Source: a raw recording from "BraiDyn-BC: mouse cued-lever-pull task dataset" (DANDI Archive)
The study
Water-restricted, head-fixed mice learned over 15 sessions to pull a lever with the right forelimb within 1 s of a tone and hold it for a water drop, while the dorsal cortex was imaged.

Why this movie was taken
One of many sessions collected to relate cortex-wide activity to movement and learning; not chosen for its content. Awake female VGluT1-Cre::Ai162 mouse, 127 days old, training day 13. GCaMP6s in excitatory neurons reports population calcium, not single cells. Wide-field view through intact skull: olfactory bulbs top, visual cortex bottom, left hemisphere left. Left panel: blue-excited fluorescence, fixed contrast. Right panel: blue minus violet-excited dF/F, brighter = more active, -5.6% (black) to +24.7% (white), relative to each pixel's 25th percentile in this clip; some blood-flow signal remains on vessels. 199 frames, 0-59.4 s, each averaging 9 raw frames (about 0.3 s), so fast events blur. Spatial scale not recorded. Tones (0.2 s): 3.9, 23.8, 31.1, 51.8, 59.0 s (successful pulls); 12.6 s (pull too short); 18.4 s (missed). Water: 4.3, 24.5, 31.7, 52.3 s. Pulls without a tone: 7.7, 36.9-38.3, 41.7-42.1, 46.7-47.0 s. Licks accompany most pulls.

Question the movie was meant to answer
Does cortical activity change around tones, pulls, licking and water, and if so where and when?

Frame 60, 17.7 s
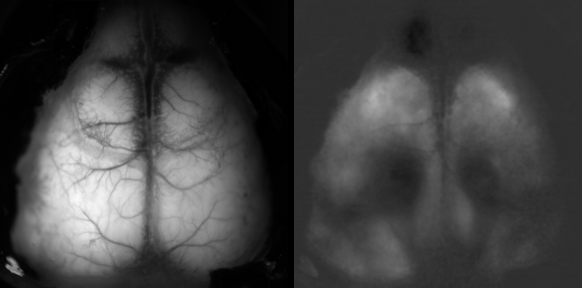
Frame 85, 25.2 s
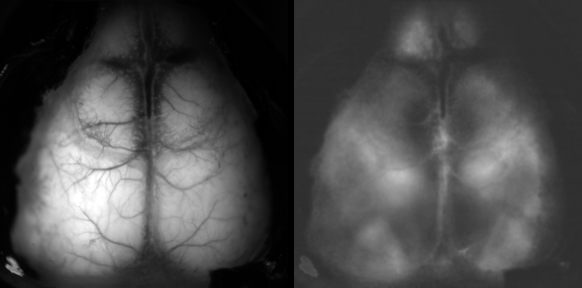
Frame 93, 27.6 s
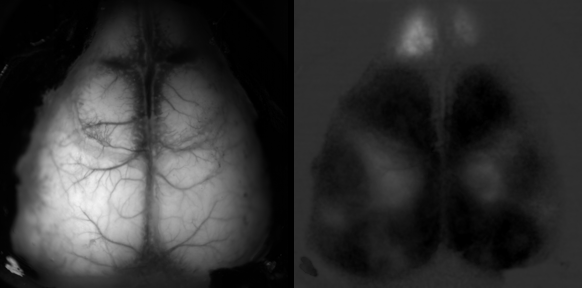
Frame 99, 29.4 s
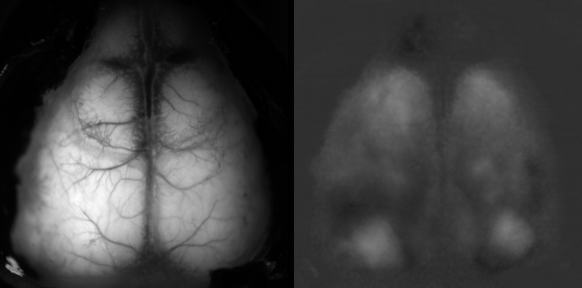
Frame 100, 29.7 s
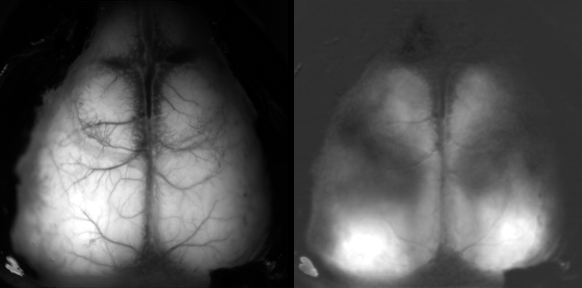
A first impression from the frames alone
Brief, near-saturating visual bursts in a still animal without a required tone, pull or water. Seen: visual cortex jumps to the top of the display range on both sides at 29.7, 45.3 and 58.5 s, and strongly at 18.6 and 21.9 s, then fades within about a second (29.7 to 30.6 s). Limb areas stay low in most of them. Dark vessels cross the bright tissue, so neuronal calcium explains them better than blood. The task has no recorded visual event at these times. Inference: saccades, blinks, screen or room light, whisking, an arousal shift or an aberrant synchronous event in the GCaMP6 line are all open.

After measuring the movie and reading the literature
Brief visual-cortex bursts while a mouse waits
In one minute the visual cortex of a waiting mouse lit up ten times for under about a second, seven of them without a tone or lever pull close by; this looks like ordinary ongoing brain activity, but eye movements, which could also cause it, were not checked.

What caused these bursts cannot be tested here: no eye, pupil, whisker or LFP signal, no darkness control. That they happen is clear.

In one minute the visual cortex of this mouse brightened briefly ten times, by 13-23% averaged over both sides, for roughly half to one second. The first reader listed five times and missed strong bursts at 10.8, 36.3 and 57.3 s. The limb area stayed low in 10 of 10, retrosplenial cortex joined in 9 and medial frontal cortex in 7. The uncorrected blue signal rises in all ten, while limb cortex and dark surround barely change and the image does not move, so display, subtraction, lamp and motion do not explain them. Averaging to 0.3 s blurs their true width and could merge faster events.

The description "still, with no event" is only partly right. Seven of ten have no tone or pull within 1.3 s; one spans a missed tone, one precedes an uncued pull, one adjoins a tone. Seven of ten fall in low-load bins. The statistical link to low load is p=0.006 with the loosest peaks but 0.07-0.17 with the eight or seven largest. Two bursts are lopsided.

The bursts recur, but thinly. Under one rule, limb-quiet visual bursts appear in 4 of 5 other movies: one on this mouse's day 12, none on day 3, and three, two and one in other mice. Only 17 of 25 visual peaks in six movies are limb-quiet; the rest come with limb activity. Thirteen still bins on day 12 contain one, and the three other mice show no significant stillness link. Stillness is thus neither sufficient nor required, and this clip is unusually rich.

The best reading is ordinary ongoing activity of the visual network in a mostly quiet animal (about 60%). The nearest paper, PMC6510533, shows strong bilateral calcium activity in still mice waiting in a task without eye movements; PMC12894671 shows spontaneous sub-second visual bouts with retrosplenial cortex, but in voltage. A shared mechanism is inferred. Eye movements are the serious rival (about 30%): they drive mouse V1 without retinal input, and a lower published saccade rate does not exclude them. Aberrant indicator-line events are unlikely by site, duration and varied shape, and the authors report none, though size and rate fall in the published range.

No passage read in the source paper describes these bursts; Fig. 7a may contain some. The archived eye video at these ten times would decide between the two leading causes. Real, but a known kind of event.

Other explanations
1) Saccade, blink or face-movement responses, about 30%. For: saccades drive mouse V1 even with silenced retinas, the load sensor does not see eyes, and two lopsided bursts would fit a lateral cause. Against, weakly: published head-fixed mice made 3.1 saccades/min and here there are 10 bursts in a minute, with varied maps. Not excluded.
2) Real light at the eye, about 4%: shielding is described, the task uses tones, intervals are irregular; no light log was seen.
3) Image light leak or motion, about 1%: limb cortex and dark surround barely change, shift no more than 0.05 px.
4) Blood-flow residue, about 1%: raw blue rises within 0.3 s, in tissue not vessels.
5) Aberrant GCaMP6 events, about 3%: published ones are mainly antero-lateral and weaker or rare in visual cortex; these last longer and vary in shape, and the authors report none. Against my reading: more than 10%, mostly bilateral, about 0.17 Hz lies in the published 0.1-0.5 Hz range. Raw 30 Hz data or LFP needed.
6) Tone response: may add to 19.2 s; the other tones show no such burst apart from 59.0 s, where the rise precedes it.

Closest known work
Nearest: PMC6510533 (opened, passages): widefield voltage and GCaMP in mice holding a wheel still, without detectable eye movement, before a stimulus; strong bilateral ongoing activity over dorsal cortex. Same: bilateral, task waiting, no overt movement, calcium. Differs: visual task, eye movements excluded, strongest near midline, visual-dominant bursts not singled out.
PMC12894671 (opened, passages): spontaneous 5-Hz bouts in V1 with retrosplenial cortex; visually evoked bouts found in these two and not in barrel or motor areas; spontaneous bouts median 480 ms after drug, 0.085 Hz in retrosplenial before drug. Differs: voltage, oscillation; no calcium envelope.
PMC7758730 (opened, passages): widefield GCaMP 3-6 Hz power falls with engagement. Differs: power, not bursts.
PMC9534749 (opened, passages): V1 saccade responses, the main rival.
PMC5604087 (opened, passages): aberrant GCaMP6 events.
PMC10089924, PMC5883328, PMC11136495 (opened, passages): arousal and spontaneous behaviour background.
What is left as new: only a count of visual-dominant calcium bursts in a tone-cued task, in one clip rich in them.

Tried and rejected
Display clipping as cause: rejected, raw blue rises at all ten. Light leak and motion: rejected. General stillness rule: not upheld (see counts). Olfactory bulb always flat: not upheld, 34.5, 43.5 and 45.3 s have 8.3, 5.2 and 2.9%. Always with retrosplenial and frontal: not upheld, 9 and 7 of 10. Single fixed pattern: maps of eight peak frames correlate 0.80-0.97 but range from V1-centred to whole visual. Periodicity: intervals of 1.5-12 s. My first draft's '5 of 5 movies' used the looser detector; the uniform rule gives 4 of 5.
Processing: each frame averages 0.3 s, so two faster events could merge and true width and rhythm are lost; the 25th-percentile baseline shifts amplitudes and makes a 12% threshold differ between clips; violet subtraction is not the cause since raw blue agrees; a one-minute excerpt cannot give a session rate. Load is a 2 s mean. ROI boxes were set by eye and reused in all mice, so other-mouse amplitudes are approximate.

